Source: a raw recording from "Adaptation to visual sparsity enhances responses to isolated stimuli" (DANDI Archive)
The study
The authors image genetically targeted neurons of the motion-vision pathways in the optic lobe of living, head-fixed flies viewing light and dark patterns. They ask how ON (brightening) and OFF (darkening) pathway neurons adapt to stimulus sparsity, that is, whether contrast changes are rare and isolated or dense.

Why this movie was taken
It is one of many recordings, across cell types and flies, made to measure visual responses. Here Tm1 neurons (OFF-pathway medulla cells) express GCaMP6f (brighter = more calcium; R41G07AD/R74G01DBD drivers) in a female, 2-7 days old. One two-photon plane, 930 nm. Top: fluorescence. Bottom: change from each pixel's median in this clip (grey none, white brighter, black dimmer). The clip is about 1 min, starting 1.4 min into a 15 min recording; 4 raw frames averaged per frame, about 0.31 s apart at the stated 13 frames/s (the file also carries a conflicting rate of 3). Background subtracted, smoothed, fixed contrast. Scale, stimulus identity and stimulus times are not recorded. Speckle is photon noise; paired black and white edges may be tissue motion; faint stripes may be stray stimulus light. The clip was not chosen for its content and may be uneventful.

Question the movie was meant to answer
Does calcium in Tm1 neurons change during visual stimulation, and if so when, where and in which direction?

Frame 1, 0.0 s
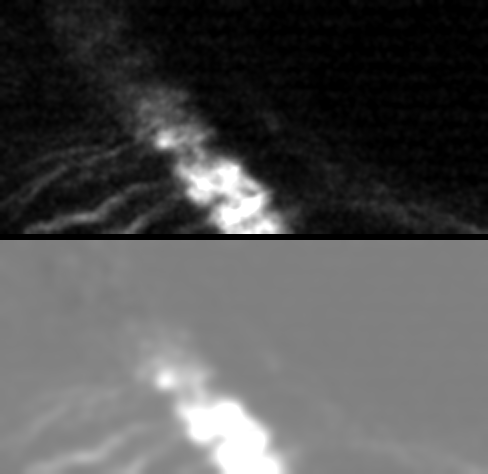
Tm1 neurons carry OFF signals inward through the fly's optic lobe. From other work, each column has one Tm1 cell, which receives OFF signals mainly from the lamina neuron L2 in the outer medulla and sends an axon into the lobula; Tm1 synapses there onto T5, the first direction-selective OFF cells. Darkening depolarizes Tm1, calcium enters through voltage-gated channels, and its terminals release acetylcholine. GCaMP6f reports that calcium, smoothed over a few hundred milliseconds, and the experiment asks how it depends on whether contrast changes are rare or dense.

Here the thin processes converging on a dense band are probably axons entering a layer of terminals, most likely in the lobula, although a medulla layer is not excluded. Neighbouring columns lie along the band, so position along it should map to position in visual space.

The terminals are already in a high-calcium state: much of the band is far above its clip median, and several axons are more modestly raised. The rise fades toward one end of the band, where a single bright spot, perhaps one terminal, stands out. This suggests that only some columns are strongly driven, or that the plane cuts the layer obliquely. The lack of paired dark and bright edges argues against sideways motion, but a focus shift remains possible, and without stimulus times the trigger is unknown.

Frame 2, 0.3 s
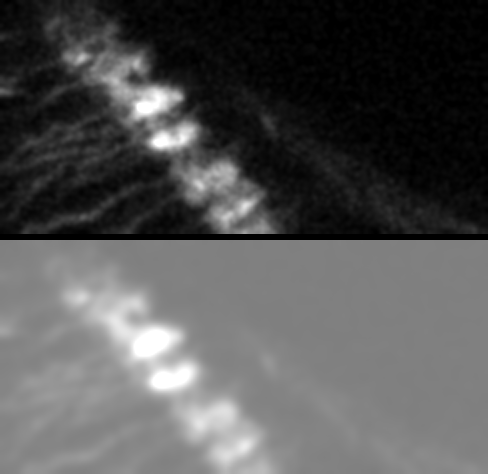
Calcium has shifted from one set of Tm1 columns to their neighbours within about 0.3 s. The terminals that were brightest have dimmed sharply, though they remain above their clip median. Farther along the band, weakly active terminals have risen, with two compact ones now strongest. The earlier bright spot persists as the inner end of one of these, which now lights up along the axon's direction, as a single columnar terminal probably would. Axons follow the same pattern: those serving the newly active stretch brighten, while those at the fading end dim.

Because the band maps visual space, this fits a dark feature moving across the field, or separate darkenings at different places; one step cannot distinguish them. The residual signal probably combines calcium clearance with GCaMP6f's slow decay. The fading terminals keep their place and outline, which argues against tissue motion. The newly lit columns also weaken my suggestion that an oblique plane explained the earlier fade.

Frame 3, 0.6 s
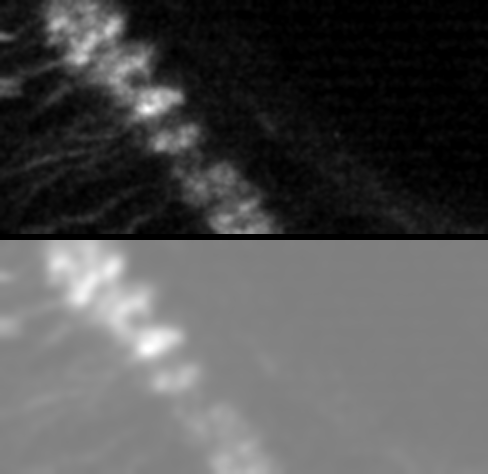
The calcium wave has moved on again in the same direction along the Tm1 array. The columns at the band's far end were nearly silent at the start; those nearest the compact terminals began filling by 0.3 s, and the whole group is now lit as a broad cluster of terminals, with nearby axon segments brightening too. Behind them the decline is staggered: of the two compact terminals, the one farther from the new activity has fallen more, while its neighbour is still among the brightest, and the columns active first keep fading along with their axons.

Three successive steps in one order make a dark edge or bar sweeping across the visual field more likely than unrelated darkenings, though ordered flashes would look similar. Each column's brief signal probably reflects Tm1's transient OFF response, drawn out by GCaMP6f decay. In other work, T5 derives direction from such staggered input from neighbouring columns. The structures stay in place, so motion or a focus shift explains this poorly.

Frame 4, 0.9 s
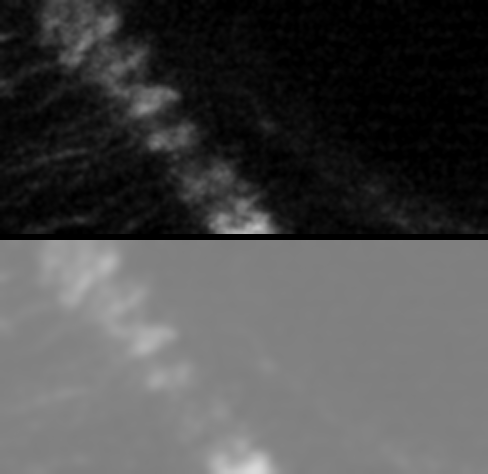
The Tm1 columns at the end of the band where this sequence began are filling with calcium again, while the rest of the array relaxes. Terminals at that outermost end have climbed well above their level 0.3 s ago. The columns next to them are still falling, so the new drive is local. The late-responding cluster at the opposite end and both compact terminals have dropped sharply but remain above median, as do some axons leading to the cluster. This probably reflects calcium clearance and the indicator's decay once the darkening has passed.

A second dark feature entering where the first did would explain this, as with a repeating pattern at roughly one cycle per second; an unrelated local darkening is also possible. If the pattern repeats, the neighbouring columns should light next in the same order. The tissue has shifted slightly, but terminal outlines persist and brightness changes in opposite directions along the band, so motion alone is unlikely to explain it.

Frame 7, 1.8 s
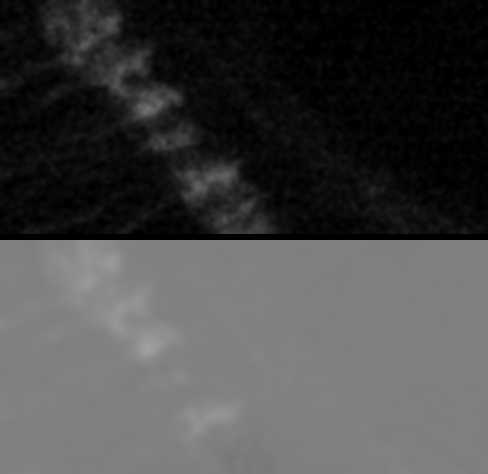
Most of the Tm1 array is relaxing, and the repeat I predicted did not follow. In the outermost terminals, the renewed calcium rise halves within about 0.3 s and reaches the clip median by 0.6 s, as expected for a brief response ending, with clearance and GCaMP6f decay setting the tail. They end slightly below median, probably because the median itself includes activity and so lies above rest. Suppression by brightening is a weaker explanation, since other work found no Tm1 response to ON bars (PMC8371135).

Their neighbours stay near median and rise only in the last step, modestly and in one compact patch, while the next columns along stay quiet. That is too late and too isolated for a second sweep at the first one's speed, so the roughly one-per-second pattern I suggested now looks unlikely; separate local darkenings fit better, and the first sequence may have been such a series. The compact terminal nearer the far cluster and the cluster itself decline more slowly than the outermost terminals, perhaps through some continuing drive, while axon signals fade.

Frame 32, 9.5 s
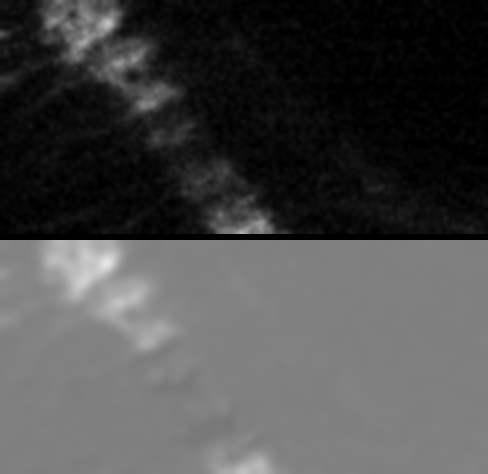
Tm1 columns respond in a succession of local bouts with only short quiet spells. At 2.2–3.1 s a modest rise passes from the terminals beside the far cluster to the compact terminal nearer it and then to the other, while the outermost terminals fill strongly, peaking at 2.8 s. At 4.0–4.3 s the terminals just inward of the outermost ones reach about four times their median, as the far cluster finally relaxes. The compact terminal nearer the cluster then doubles at 5.8 s, and its neighbour nearly doubles by 6.5 s, as small darkenings affecting single columns would cause. At 8.0–8.6 s all columns lie near or below median. The outermost terminals rest almost 30% below theirs, so the median lies above resting calcium there.

At 8.9 s the outermost terminals fill alone, to about three and a half times median. By 9.5 s their rise has fallen to less than half, and the far cluster, the adjoining terminals and the compact one beside them, with their axons, are filling. The columns between stay quiet. The two ends are thus driven about 0.6 s apart, and a narrow edge passing between them should have lit the middle, so separate darkenings in different parts of visual space fit better.

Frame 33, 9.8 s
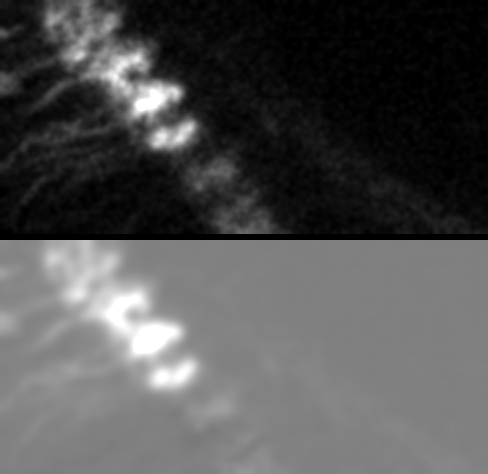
Calcium is spreading inward from the far cluster along the Tm1 array, opposite to the first sequence. The compact terminal nearer the cluster, moderately active at 9.5 s, is now the strongest. The second one, then near its median, has filled abruptly, and the next columns inward have begun a weak rise. The cluster stays elevated, but parts of it have dimmed. Several axons brighten alongside the terminals, consistent with depolarization reaching the terminals and opening calcium channels within 0.3 s.

The outermost terminals have fallen almost to median, so the response they began at 8.9 s is ending as this one grows.

This ordered recruitment makes a dark feature travelling the opposite way plausible for the present bout, with the outermost activity belonging to an earlier event. A darkening that simply expands, or successive local ones, would look similar. A moving feature should next drive the middle columns strongly.

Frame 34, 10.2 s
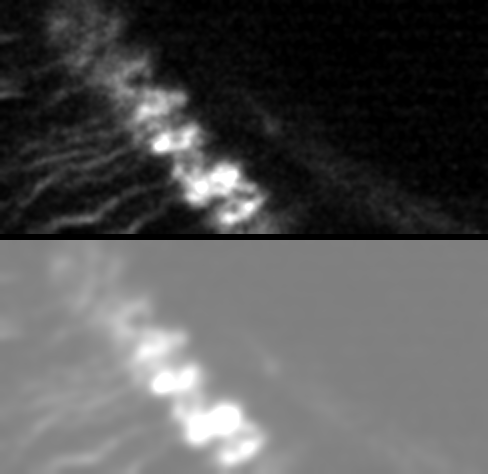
The calcium wave has reached the middle Tm1 columns, as a moving dark feature should make it do. Terminals that were near median at 9.8 s have filled abruptly and are now the strongest in the array, and the next ones outward have switched on too. Two axons running toward this stretch brighten with them, so each responding cell probably depolarizes along its length.

Behind this front, calcium falls in the order it rose: the far cluster and its axons have dimmed most, and the nearer compact terminal is well down. The second has filled a little further, especially on its axon-facing side, so its decline has not yet begun. The fast rise and slower, staggered fall suggest brief OFF responses drawn out by clearance and GCaMP6f decay.

Separate, unrelated darkenings now look unlikely for this bout. A bar, or the advancing edge of an expanding dark area, would look the same, since transient cells fall silent behind either. Tissue motion cannot explain terminals appearing so strongly in place.

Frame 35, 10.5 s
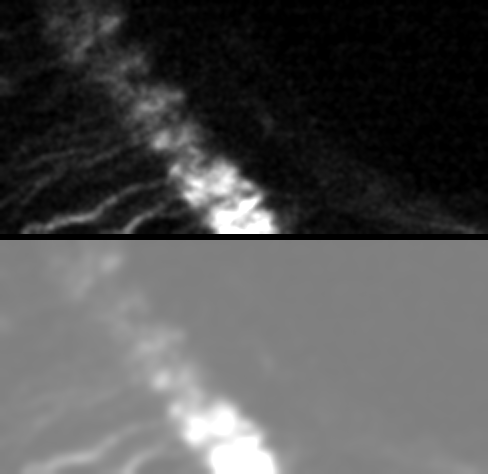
The calcium wave has now crossed the imaged Tm1 array and reached the outermost terminals, where the first sequence began. They were only moderately raised at 10.2 s and have filled abruptly to become the strongest. The columns just inward of them are still rising, while the middle columns beyond stay high but are starting to dim. Farther back, the second compact terminal has lost more than half of its rise, the first is weaker still, and the far cluster has fallen to about twice its median.

Recruitment in this order, end to end in about 1 s, makes a dark feature travelling opposite to the first one the best reading, though ordered local darkenings remain possible. The outermost cells also responded at 8.9–9.2 s, so that recent activity did not stop them firing up again; the saturated display hides whether it changed the response size.

Two axons leading to the active stretch keep brightening as the middle terminals begin to decline, perhaps because some serve later-driven columns or because axonal calcium lags. Terminal outlines hold their place, so slight tissue shift cannot explain the rise.

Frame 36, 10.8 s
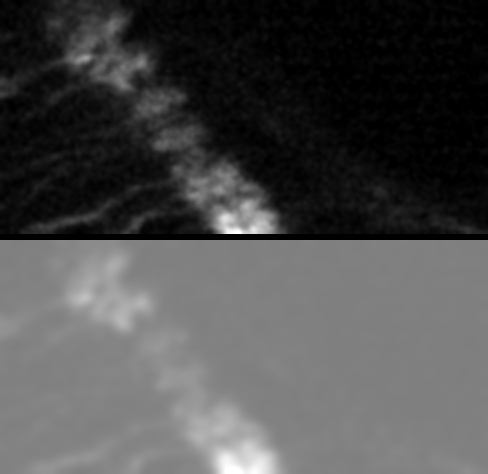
The far Tm1 cluster is filling with calcium again while the columns at the opposite end relax. The inner part of the cluster and the terminals adjoining it had fallen to about twice their median at 10.5 s and have now risen to about three and a half times it; thin axons leading toward them brighten too, so these cells are probably being newly depolarized. Both compact terminals keep falling toward median, so this is not leftover signal from the sweep.

The middle columns have lost much of their signal within 0.3 s, and the outermost terminals are dimming but remain strongest. The two axons serving that stretch now dim as well, so their late brightening was short-lived, as a lag or later-driven columns would predict.

Renewed drive where the sweep began could be a second dark feature following the first, or an unrelated local darkening. The similar re-lighting at 0.9 s led to no repeat, so only a subsequent rise in the compact terminals would support another sweep.

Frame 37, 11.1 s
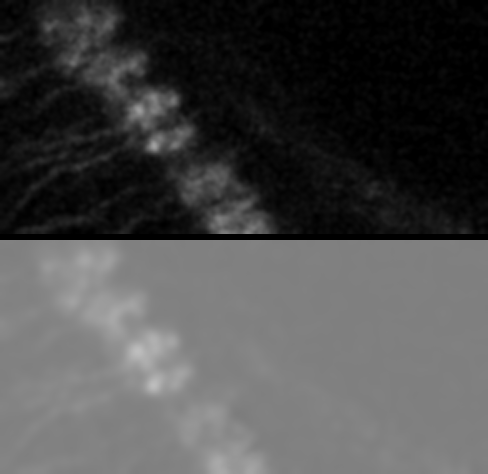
The second sweep is gaining support: both compact Tm1 terminals have refilled with calcium within 0.3 s, the test I set at 10.8 s. They had been falling toward median and are now the strongest in the array, while the far cluster that rose before them has begun to dim. Thin axons leading toward them brighten too, consistent with newly depolarized cells.

The middle columns and the outermost terminals keep losing calcium, as do the axons serving them, so the first wave is decaying while the next advances. The cluster and compact terminals are each re-driven about 1.3 s after their earlier response, which fits a second dark feature following the same path, though ordered local darkenings remain possible. If so, the middle columns should rise next.

The whole band has shifted slightly sideways, but terminals brighten and dim in different places while keeping recognizable outlines, so motion does not explain the pattern.

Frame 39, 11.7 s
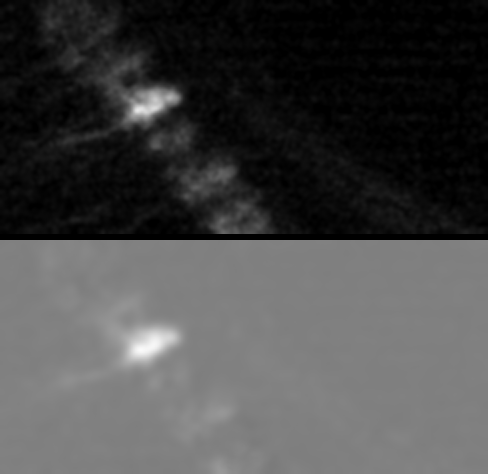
Calcium is now concentrating in a single Tm1 column instead of travelling on. By 11.4 s the compact terminal nearer the far cluster has filled further. It stays very bright at 11.7 s, more than four times its median, while the other compact terminal falls close to median, as do most of the far cluster and the outermost terminals. One axon leading to the active terminal brightens with it, then dims somewhat, so high calcium in the terminal outlasts the axon's peak. The other axons fade.

The middle columns did not take over: they rise at most slightly at 11.4 s, then dim. That fails my test, so the second sweep I favoured at 11.1 s now looks doubtful. A local darkening, or a feature that stopped or changed course, fits better.

Because neighbouring terminals decay over the same interval, indicator kinetics alone cannot explain this plateau; the column is probably still being driven, or was driven twice in quick succession. Its stable outline argues against tissue motion.

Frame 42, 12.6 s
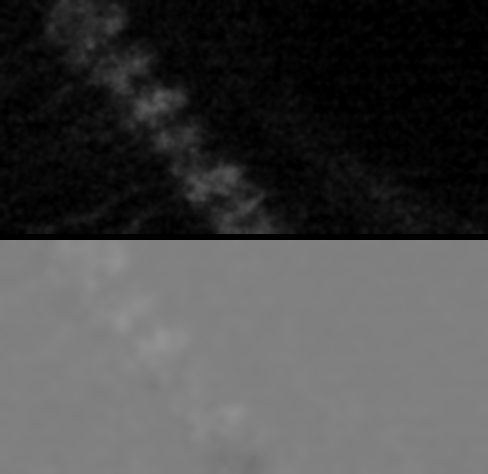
The driven Tm1 column has now stopped responding, and the whole array is relaxing to near its median. Calcium in the compact terminal falls by roughly half between 11.7 and 12.0 s, is lower again at 12.3 s, and is only modestly above median by 12.6 s, while its axon fades into background. This decline is about as fast as that of the outermost terminals after 0.9 s. The cell therefore clears calcium normally, which strengthens the view that continued or repeated drive, not slow indicator decay, held it high until 11.7 s.

The middle columns rise only faintly at 12.3 s, and no strong wave follows, so a local darkening still fits better than a second sweep. At 12.6 s the outermost terminals sit about 25% below median, the level at which they also rested between 5 and 8 s, so this looks like rest rather than suppression. The weak brightening of the far cluster is too small to call a clear response. With stimulus times unknown, whether the dark feature left or the cells adapted to it remains open.

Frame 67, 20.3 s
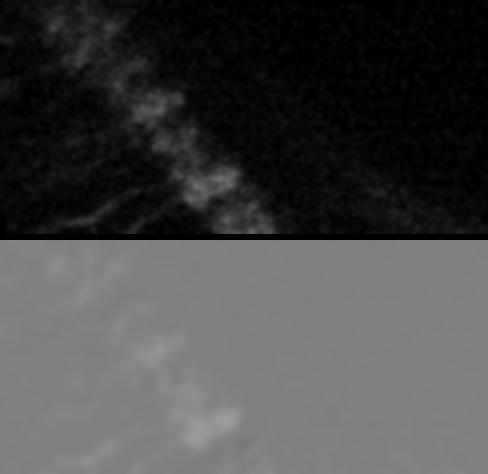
Tm1 columns respond in two bouts spread over the array, with near-rest between them. At 14.5–14.8 s the compact terminal nearer the far cluster, the column driven at 11.7 s, reaches about three times its median. The outermost terminals do almost the same and the far cluster about doubles, while the other compact terminal changes much less. All are falling by 15.1 s and near median soon after, so simultaneous but uneven drive at several places fits better than a sweep.

The second bout is ordered. A middle column brightens at 18.5 s, the compact terminal beside it at 18.8 s, and by 19.1 s the one nearer the far cluster is the strongest of the three, with axon signal alongside. A dark feature moving briefly across these columns toward the cluster could do this, as could successive local darkenings. The outermost terminals fill separately at 19.1–19.4 s, to about three and a half times median, and relax by 20.0 s. At 20.3 s the middle columns brighten again together with the clearest axon.

At 17.8 s the whole band falls about 10–35% below median with little tissue displacement, so the median probably lies above true resting calcium, although a focus shift could contribute.

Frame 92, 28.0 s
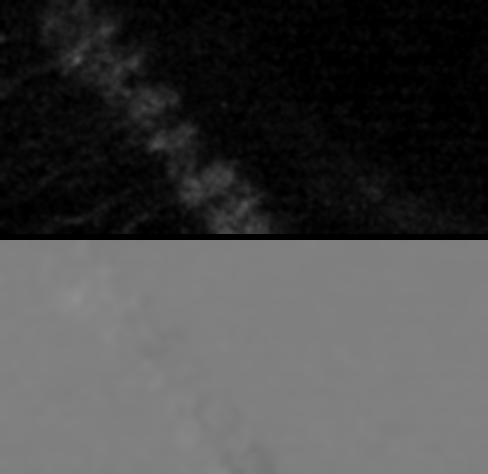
The middle Tm1 columns end one bout as the far cluster begins another, and only brief, weaker rises follow. The middle columns and their axons stay raised until 20.9 s, fall to near median at 21.2 s, and part of them brightens again at 21.5 s. The far cluster reaches about twice its median at that same moment. Another axon, leading to the compact terminal nearer the middle columns, also brightens, with a bright spot where it enters. That terminal and the ones beside the cluster rise modestly by 21.8 s. Activity at both ends of this stretch with weaker drive between favours separate darkenings, though a brief sweep inward from the cluster remains possible.

By 22.8 s all columns lie slightly below median. Weak rises at 23.4 and 24.6 s fade within a few tenths of a second. At 27.1–27.4 s the inner side of the far cluster responds more clearly, to about two and a half times its median, with its axon brightening, while the outermost terminals rise by about half. At 28.0 s a faint signal remains at the cluster, as expected from calcium clearance and indicator decay.

The quieter spells probably reflect a lack of local darkening; adaptation cannot be tested without stimulus times.

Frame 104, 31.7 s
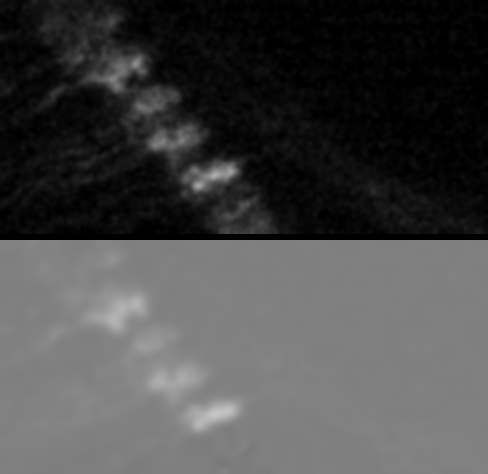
Tm1 columns break a short near-rest with a burst that starts at the outermost end and then involves most of the array. Weak rises in the far cluster and middle columns at 28.6–28.9 s fade by 29.5 s, too small to count as clear responses. At 31.1 s the outermost terminals fill alone, to about two and a half times their median. By 31.4 s they have lost most of that rise, while a middle column, both compact terminals and the terminals beside the far cluster start to fill. All of these peak together at 31.7 s. Axons leading toward the terminals beside the cluster and toward the compact terminal nearer the middle columns brighten with them.

The order begins as in the first sequence, outermost end first, but no front travels through the rest: separated columns rise within the same 0.3 s step. The terminals beside the cluster reach about three times median, the compact terminal nearer the middle columns somewhat less, and the one nearer the cluster is weakest. A local darkening at one end followed by a broader, uneven one fits best, although a feature crossing faster than the sampling could look similar.

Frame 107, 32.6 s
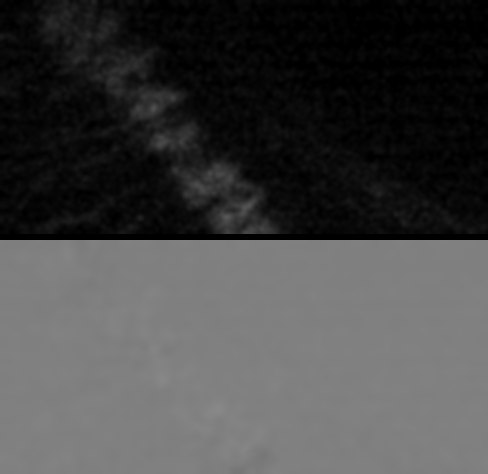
The Tm1 burst ends without strongly recruiting the far cluster, and the whole array relaxes to near its median by 32.6 s. The middle columns and the terminals just inward of the far cluster lose calcium steadily from 31.7 s, and the axon serving the latter fades too. The compact terminal nearer the middle columns holds its signal longer, until 32.3 s, perhaps because it was driven slightly later or longer. The outer part of the far cluster shows only a faint rise, so a feature crossing the whole array looks unlikely, although one could have stopped or faded.

Instead, the terminals just inward of the outermost ones fill by 32.0 s, having been near median 0.3 s earlier. They stay moderately raised at 32.3 s, then fall. This points to a second local darkening near that end about 0.9 s after the first, mainly reaching cells beside those that responded at 31.1 s. Its opposite timing to the fading neighbours argues against tissue motion.

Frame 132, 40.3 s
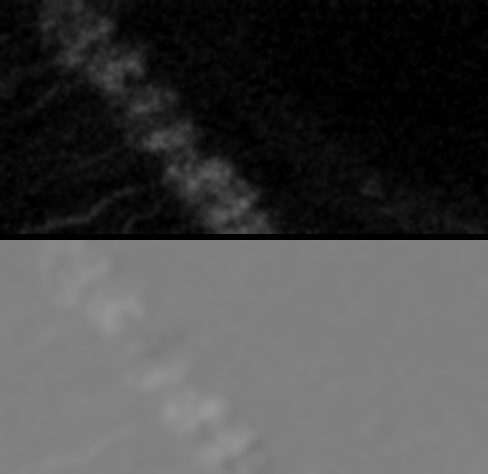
Tm1 columns stay near resting calcium for several seconds after 32.6 s, then one end of the array, beside the stretch served by the two clearest axons, responds alone. At 37.8 s the outermost terminals reach nearly four times their median while most other columns sit slightly below theirs. A similar faint dip occurs at 33.8 s without any response, so it more likely reflects true rest lying below the median than suppression by active neighbours.

This signal has decayed to median by 38.5 s. A second response begins at 39.1 s and peaks at 39.4 s, over four times median, and now strongly includes the terminals just inward. These are two separate responses about 1.6 s apart, the second reaching more columns, as two local darkenings of different extent or position would cause. The re-firing shows that any refractoriness is brief.

At 40.3 s much of the array is modestly raised and several axons are more visible. The band jumps sideways in that same frame, but a comparable jump at 36.0 s raised nothing broadly. Weak, widespread OFF drive is therefore possible, although a focus change remains an alternative; I would not call this a wave.

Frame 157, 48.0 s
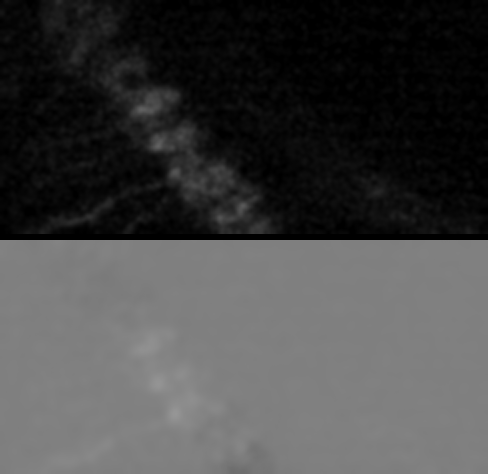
A single Tm1 column responds twice within a few seconds. The compact terminal nearer the far cluster starts to fill at 40.9 s and peaks at 41.5 s, above three times its median, while its neighbours stay near median throughout the rise and thin axons running toward that stretch brighten. With one Tm1 per column, this is probably one cell driven by a small local darkening, since a passing edge should have recruited adjoining columns. By 42.8 s the terminal is only slightly raised, a normal decay without sustained drive. At 44.9 s the same terminal reaches about twice its median, again without its neighbours, and is back by 45.5 s. The second rise is about half the first; weaker drive and adaptation cannot be separated without stimulus contrast.

The outermost terminals also reach about twice their median at 45.2 s, slightly after that second response, which suggests a separate darkening.

The widespread rise of 40.3 s has gone by 40.9 s. At 48.0 s both compact terminals and the inner edge of the middle columns rise modestly, and the clearest axon, which enters the middle columns, brightens too. This suggests weak depolarization of several neighbours, but a small tissue or focus shift could contribute.

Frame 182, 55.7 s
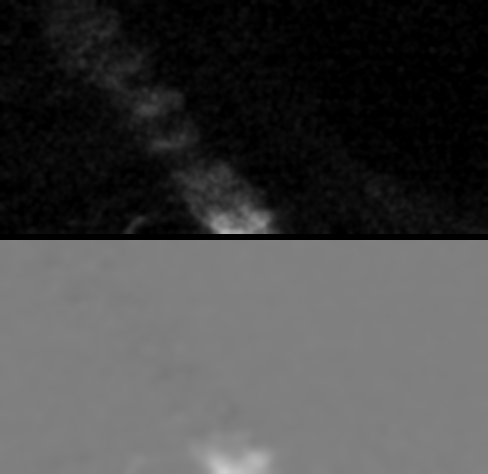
The outermost Tm1 columns respond repeatedly, with briefer events elsewhere in the array. At 48.3 s the compact terminal nearer the far cluster reaches about two and a half times its median while its neighbours change little. The outermost terminals follow at 48.9–49.2 s, rise weakly at 51.4 s, exceed five times median at 53.2 s and are clearly raised again at 55.7 s, with levels near or below median between. A short axon segment beside them brightens strongly with the 53.2 s response, which supports depolarization of these cells over a focus change.

The largest response has a broader onset. At 52.6 s the inner side of the far cluster and the terminals beside it double, and the other columns and several axons rise modestly; the cluster then fades as the outermost end climbs. A weak feature moving toward that end could do this, but the middle columns never become strong, so two darkenings fit as well. The compact terminal nearer the middle columns rises briefly at 53.8 s.

Repeated activity at one end fits local darkenings in one part of visual space, or a feature moving just outside the imaged columns. Response size rises and falls without a trend, so there is no sign of progressive loss, but unknown contrast leaves adaptation untested.

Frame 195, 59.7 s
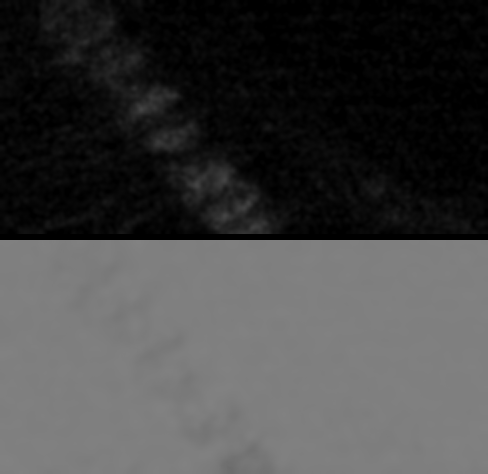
A single Tm1 column responds twice within about 2 s, and the array then returns to rest. By 56.3 s the compact terminal nearer the middle columns has filled to about twice its median, and it holds this at 56.6 s. The terminals just inward of the far cluster rise modestly, while the other compact terminal between them stays near median. The outermost terminals, still high at 56.0 s, have lost most of their signal by then. The skipped column again favours separate local darkenings over a sweep.

The active terminal is nearly back to median by 56.9 s and there by 57.8 s, so its moderate rise at 58.5 s is probably new drive. A long axon brightens with it, ending at a bright spot on the terminal's inner edge, as expected if both belong to one depolarized cell. Other axons also look clearer, so a slight focus shift may contribute. The second peak is weaker, but unknown contrast leaves adaptation untested.

The outermost terminals rise modestly once more at 57.5 s and are fading at 57.8 s. By 59.7 s the whole band sits about 20–35% below median, close to its level in other quiet spells, again suggesting that true rest lies lower.

